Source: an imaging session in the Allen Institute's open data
# Motor cortex cells come and go while one licking neuron earns the water

For twelve minutes, one neuron in a mouse's motor cortex brought a water spout to the animal's mouth on every trial. It showed no sign of learning to do so. It was a cell that fired when the mouse began to lick, and it was busy enough to meet the task's demands. Then it went quiet, and the mouse began to fail.

Its neighbours suggest that going quiet is an ordinary thing for these cells to do. Many worked for a few minutes and stopped. A few were silent for dozens of rewards and then responded to nearly every one. Another group, prominent at rest, shut down when the task began, and many of them came back while the mouse was still succeeding. The tissue as a whole repeated the same rise and fall around every drink, but the cells taking part changed within a quarter of an hour.

## The circuit and the experiment

Layer 2/3 of motor cortex is a densely interconnected network. It combines input from sensory cortex, frontal cortex and thalamus, and feeds the deeper layers that send commands to the brainstem and spinal cord. A brain-computer interface tests how flexible this network is by making reward depend on one chosen cell, the conditioned neuron. In published work on this task, mice raised that cell's activity about 2.2-fold within 40 trials, while most surrounding cells changed little (Daie and colleagues, 2026, bioRxiv preprint).

Here, two-photon imaging followed 186 cells, 150 micrometres deep in primary motor cortex, in a 20-week-old wild-type female. She had received injections 97 days earlier, presumably of a virus carrying the green calcium indicator. The cell types and her previous training are not stated in the records. Fifteen minutes of task lay between two three-minute rests.

On each trial the spout withdrew and a tone sounded. Fluorescence in the conditioned neuron above a threshold then stepped the spout back toward the mouth. If it arrived within ten seconds, a lick released water. After a reward, the neuron had to fall below threshold before the next trial could begin. The mouse earned water on 59 of 66 completed trials. Licks registered only when the tongue touched the spout, and no other movement was tracked directly.

Activity is given below as a percentage of each cell's baseline fluorescence. A transient is a sharp rise in fluorescence, probably a burst of spikes. Neuropil is the mesh of axons and dendrites between cell bodies. All measurements come from this one session in one mouse, and the mechanisms are interpretations.

## 1. The conditioned neuron marks the start of licking

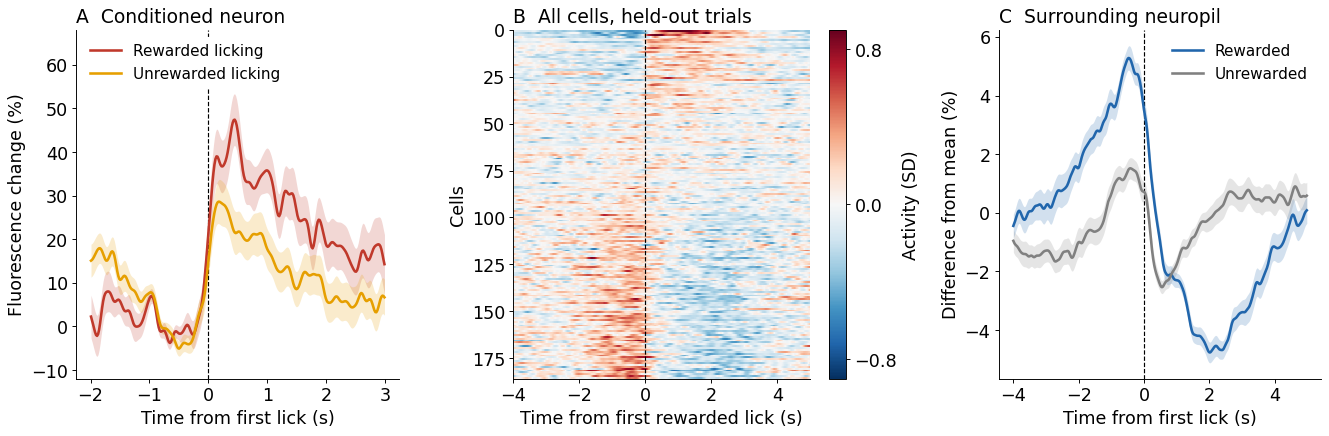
The conditioned neuron began to brighten about a tenth of a second before the tongue first touched the spout (panel A). Over the first 53 trials it rose by 39% at the start of rewarded licking and by 24% at the start of bouts that brought no water. Of its 78 transients in that period, 55% fell within half a second of a bout's first lick, against 18% expected by chance.

The spout's arrival did not excite it. On 33 trials the rewarded lick came more than a second after arrival. The cell changed by −3% at arrival and by +45% at the lick. The brain does shift slightly with each lick, but about two-thirds of the rise remained after allowing for this. The cell's signal also outlasted the shift, and it rose while the surrounding tissue was dimming.

This timing did little for the task, because licking mostly came after the spout had arrived. Trial by trial, the cell was about as active while bringing the spout in (37% above baseline) as during the rest of the trial (34%). Its activity after reward held up the next trial, once for 33 seconds. Waiting for it to quieten took up 41% of the time in those first 53 trials.

What made it a workable controller was the sheer amount of its activity. It sat above threshold 73% of the time. In a simulation of the task, the same activity shifted at random in time still won about 50 of 53 trials and caused nearly as much waiting.

The cell also gave a burst of 22% when the spout withdrew, which was larger on trials when the brain moved more. It probably receives a command for, or feedback from, a movement of the mouth, and the departing spout may have provoked such a movement. A postural adjustment that accompanies licking would fit equally well.

## 2. Licking excites some neighbours and suppresses others

Licking divided the population (panel B). With rewarded licking, 37 cells (20%) became more active and 89 (48%) became less active. Unrewarded bouts, mostly a few extra licks after a drink, moved 84% of the first group and 97% of the second in the same direction, so the division follows the action and does not need a fresh drop of water. Other events mattered far less. Eight cells responded reliably at the start of a trial, and one at the spout's arrival.

The neuropil moved with the suppressed cells (panel C). It climbed for about two seconds, peaked 5% above its mean half a second before the first lick, and sank to 5% below its mean two seconds afterwards. It fell at all 59 rewards. When the mouse was slow to collect, the climb waited for her: neuropil stood at +1.7% when the spout arrived and +5.6% just before the lick.

This shared signal, which may partly reflect blood volume, leaks into the cells, so it is uncertain which group is the larger. Harsher corrections for it leave about 20 to 56 suppressed cells and as many as 70 excited ones, and the harshest leaves almost no cell with a reliable climb. The suppression is nevertheless more than a darkening of the image. On trials not used to choose them, suppressed cells began 64 transients in the two seconds before licking and only 9 in two seconds of drinking.

Part of this patch therefore seems engaged by whatever precedes a lick, perhaps preparation or a movement of the limbs or body. That activity ends as licking starts, possibly through local inhibition or the withdrawal of excitatory input. The conditioned neuron belonged to the group that came on at the changeover.

## 3. The conditioned neuron did not adapt, and then fell quiet

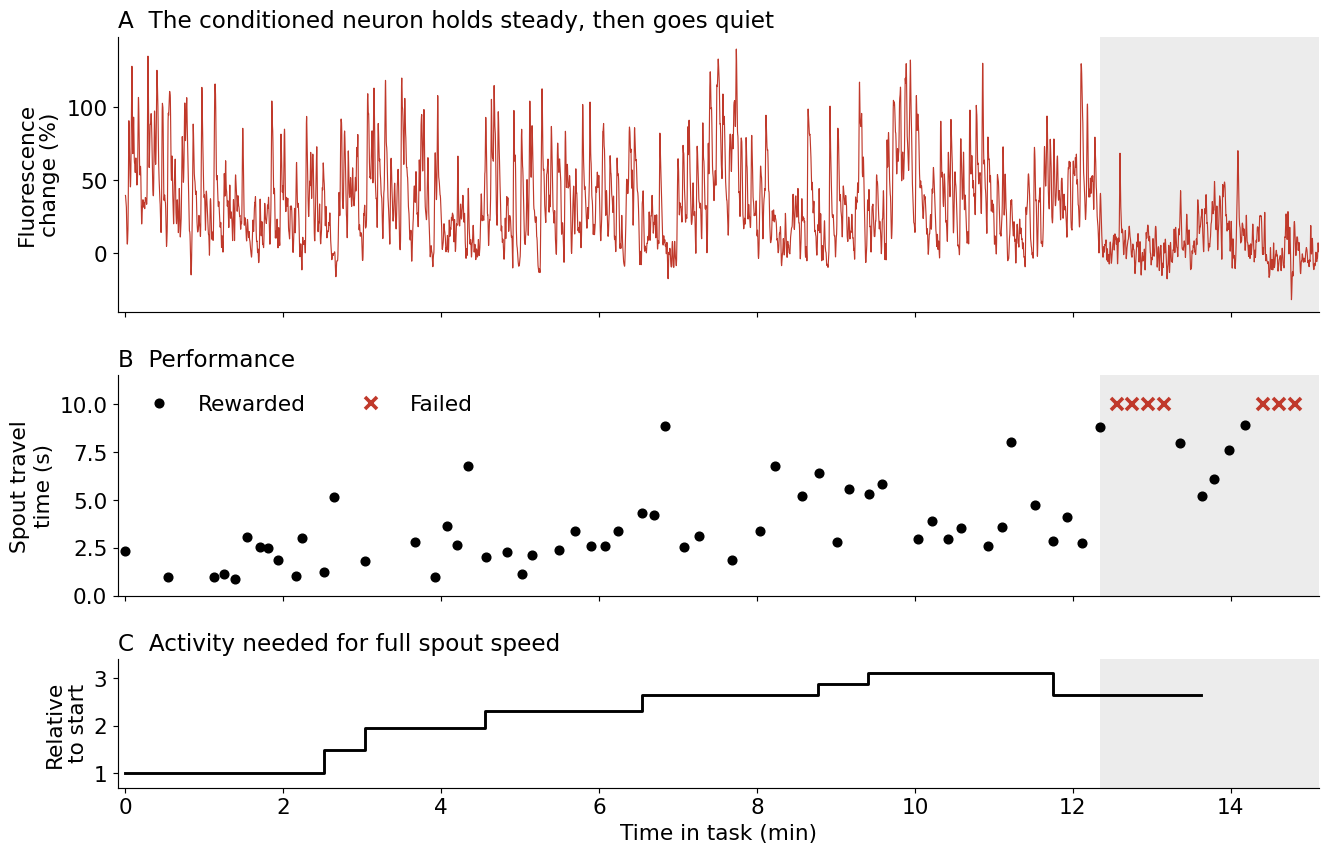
Over the first ten minutes the task was made harder in six steps, until full spout speed required 3.1 times as much activity above threshold (panel C). The neuron did not compensate. It averaged 42% above baseline during the spout's approach in the first eleven trials, and 38% in the thirteen trials around the hardest settings. Its activity in the first second of the trial showed no reliable upward trend. The spout simply took longer, a median of 3.9 seconds in place of 1.9.

This departs from the published average, and there is a plausible reason. The first 54 trials were all rewarded. Extra activity could save a second or two but could not turn a failure into a success, so there was little to learn from.

At 12.3 minutes, shortly after the demand had been eased, the cell's mean activity dropped from 38% to 8% (grey shading). Its transients fell from 6.3 to 0.7 per minute. The drop came one trial before the first failure, so failure did not start it. Seven of the next twelve trials failed, and the cell stayed mostly quiet through the final rest.

The rest of the circuit carried on. The other cells together produced 144 transients per minute just before the drop and 143 after it. Nearby neuropil and the typical neighbouring cell changed in brightness by about 1%, which argues against a loss of focus. The other lick-excited cells kept their average response, 11% before and 12% over the six remaining rewards.

The mouse may have been tiring of the task. Brain movement, a rough index of fidgeting, occupied 16% of the time, down from 23%, and she licked less, although the spout was also more often out of reach. She still collected every reward that arrived. She may have dropped a movement that drove this cell, or the cell may have reached the end of an active spell. At least five other cells fell further over the same minutes.

## 4. Cells work in spells lasting minutes

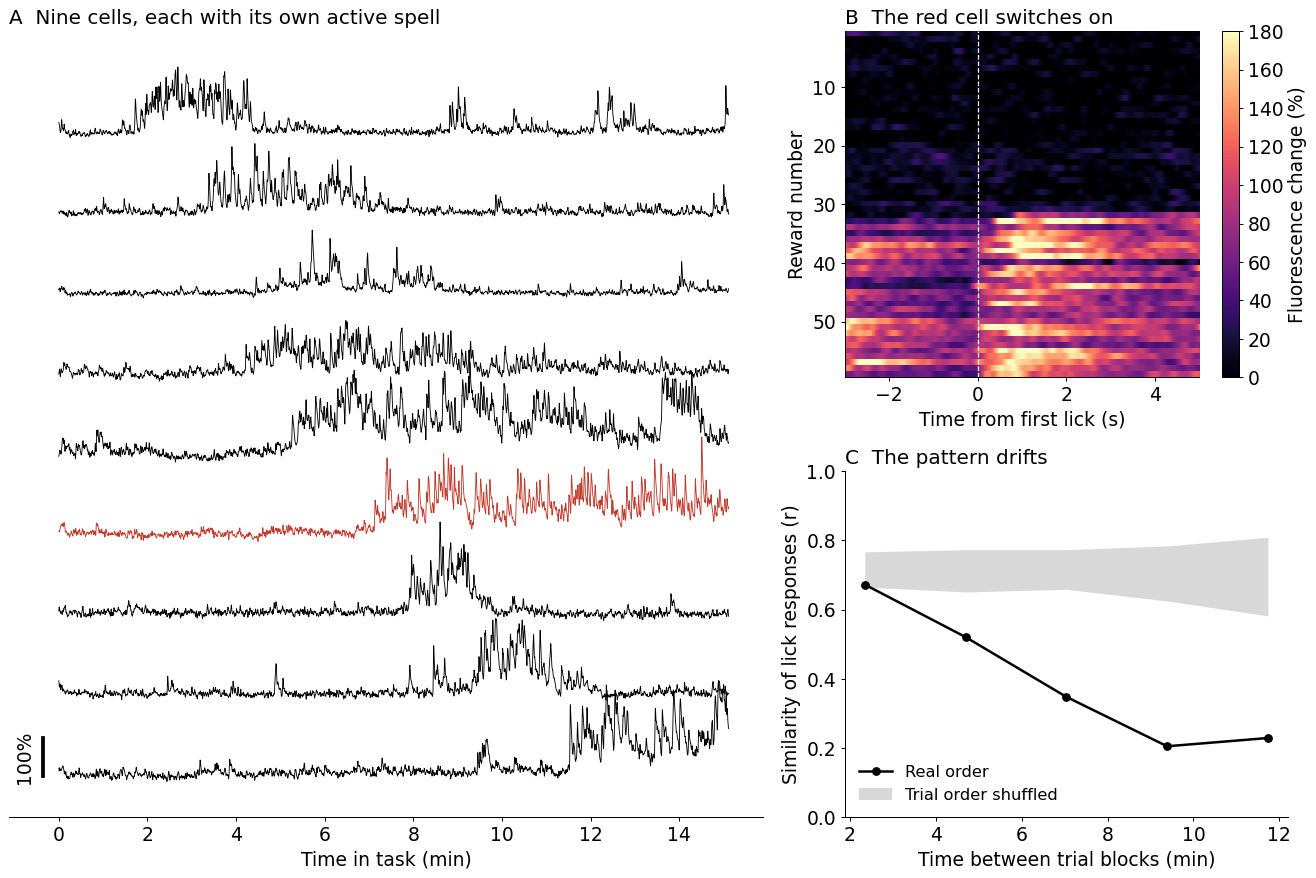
Many cells did most of their firing in one part of the session (panel A shows nine clear examples). Among the 69 cells with at least ten transients, the typical cell packed 53% of them into its busiest three minutes, against 40% with the order of trials shuffled. Twenty-four cells were individually more concentrated than chance allows, where three or four would be expected. The typical cell's longest gap between transients was 4.2 minutes, against about three by chance. The conditioned neuron was exceptional here: it had the most transients of any cell and the second most even spread.

The spells were largely independent of one another. Slow changes in transient rate correlated at only 0.03 between cells on average, and no better between close neighbours. A single rise or fall in arousal, scaling all cells together, would not produce this.

The population's response to drinking drifted too (panel C, which compares shorter blocks of rewards). The pattern across cells during the first 20 rewards correlated at 0.28 with the pattern during the last 20. Randomly interleaved sets of rewards correlated at 0.85. Of ten cells reliably excited early, only two were among the eighteen reliably excited late, whereas about half carried over between random sets. Of 26 cells that responded at both ends, 23 kept the same sign, but most of these were suppressed cells sharing the neuropil's dip. With that signal fully removed, only about three in five kept their sign.

Behaviour and optics explain some of this. Drinking shortened from about 16 licks per reward to about 10, but early and late bouts of similar length still correlated at only 0.39, against 0.79 when mixed. Allowing for brain movement raised the early-to-late correlation only to about 0.35. Slow change in the image tracked about a tenth of the variation in a typical cell's rate. Two small apparent shifts of focus occurred, and the spells persisted in the stretch between them.

Drift in cortical responses is usually described over days to weeks. One guess for this much faster turnover is that many cells receive similar lick-related input, while slow changes in excitability or inhibition decide which ones cross the threshold for bursting. Unseen changes in posture could also recruit different cells at different times.

## 5. A few cells switch on within one trial

The most striking cell (red in panel A, and shown trial by trial in panel B) had no detectable transient for seven minutes and responded to none of the first 31 rewards. It fired just after the 32nd. From then on it responded to 25 of 28 rewards, with an average rise of 60%, and produced 53 transients. The neuropil around it changed by less than 2%. Two other cells, about eight cell widths apart, began lasting spells together at the 23rd reward. These examples were picked out for their abruptness and are not typical.

In the hippocampus, a single prolonged dendritic spike can strengthen recently active synapses and give a silent cell a place field (Milstein and colleagues, 2021, eLife). The switch seen here resembles that, but two details weaken the comparison. The cell's first transient was only half the size of its response to the next reward, so there was no outsized founding event. Its fluorescence had also crept from 5% to 18% above baseline shortly beforehand. A gradual rise in excitability that uncovered an existing input fits at least as well as new learning at synapses.

## 6. Cells active at rest drop out, and many return before performance fails

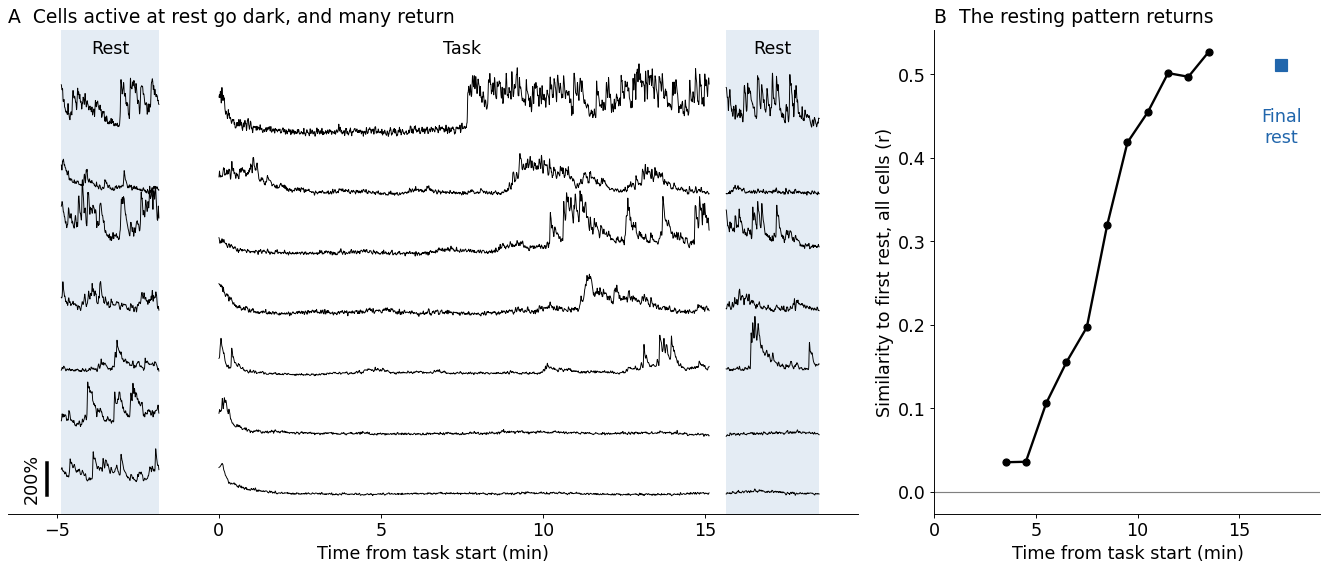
Part of the turnover had a direction. The 15 cells with the largest swings of fluorescence in the first rest entered the task at a median of 124% above baseline. Between the second and fifth minutes they were at 7% (panel A shows seven of them).

Between minutes two and seven, only one of the 15 had a sustained episode, meaning ten seconds averaging more than 50% above baseline. Of the other cells, 37% did. In the last five minutes, ten of the 15 had such an episode, while the proportion among the others was unchanged at 36%. A few never returned.

The pattern across all cells moved the same way (panel B). Between minutes two and five, how active a cell was bore no relation to how active it had been at rest, with a correlation of 0.04. By the last three minutes the correlation was 0.53, as high as in the final rest itself. Most of this return took place while the mouse was still succeeding on every trial. It lay mainly in large, slow swings of fluorescence: the trend was weaker without the 15 leading cells, and reached only about 0.1 in counts of sharp transients.

One reading is that the first rewards put the circuit into an engaged state that suppresses the resting ensemble, and that this state wears off as thirst declines. If so, the cortex showed fading engagement minutes before the success rate did. This is a guess, since the session contains just one such cycle, arousal was not measured, and the whole field was about 18% brighter in the first rest.

These cells were also unusual optically. They were 1.6 times as bright as their surroundings, against 1.2 for other cells, and many looked filled, without a dark nucleus. The nine that began the task strongly active faded with a median time constant of about 26 seconds, whereas transients in dim cells halved in about half a second. Months of viral expression can fill nuclei with indicator and slow a cell's signals (Geng and colleagues, 2022, eLife). Their long glow should therefore not be read as sustained firing. The conditioned neuron and the cell that switched on at the 32nd reward were just as bright and also looked filled, so they may not be typical of healthy cells. Overloading is unlikely to explain the spells in general, which were just as concentrated in dim cells.

## 7. At least a quarter of the cells show no reliable link to the task

Fifty cells (27%) showed no reliable change at trial start, at spout arrival, in the lead-up to licking, or during licking with or without water. Twelve of them were nearly silent, with fewer than three transients. Fifteen were plainly active, with ten or more. The top trace among the nine examples above is one of these: it fired intensely for over two minutes with no reliable link to the task.

Such cells may follow limb or whisker movements that were not tracked, or their spells may have covered too few trials to reveal a preference. Harsher corrections for neuropil raise their share to a third or more, and cells that never fired would mostly have escaped detection, so the true share of uninvolved cells is probably higher.

## What this patch of cortex suggests

On the scale of seconds this circuit was dependable. Activity built before a lick, fell during drinking, and gave way to a different set of lick-excited cells. On the scale of minutes its individual members were much less so. A downstream area pooling many inputs might tolerate that turnover, but an interface listening to a single cell is exposed to it. The same slow changes could also pass for learning. Had the cell that switched on at the 32nd reward been the conditioned neuron, its trace would have looked like sudden mastery, yet it had no control over the spout.

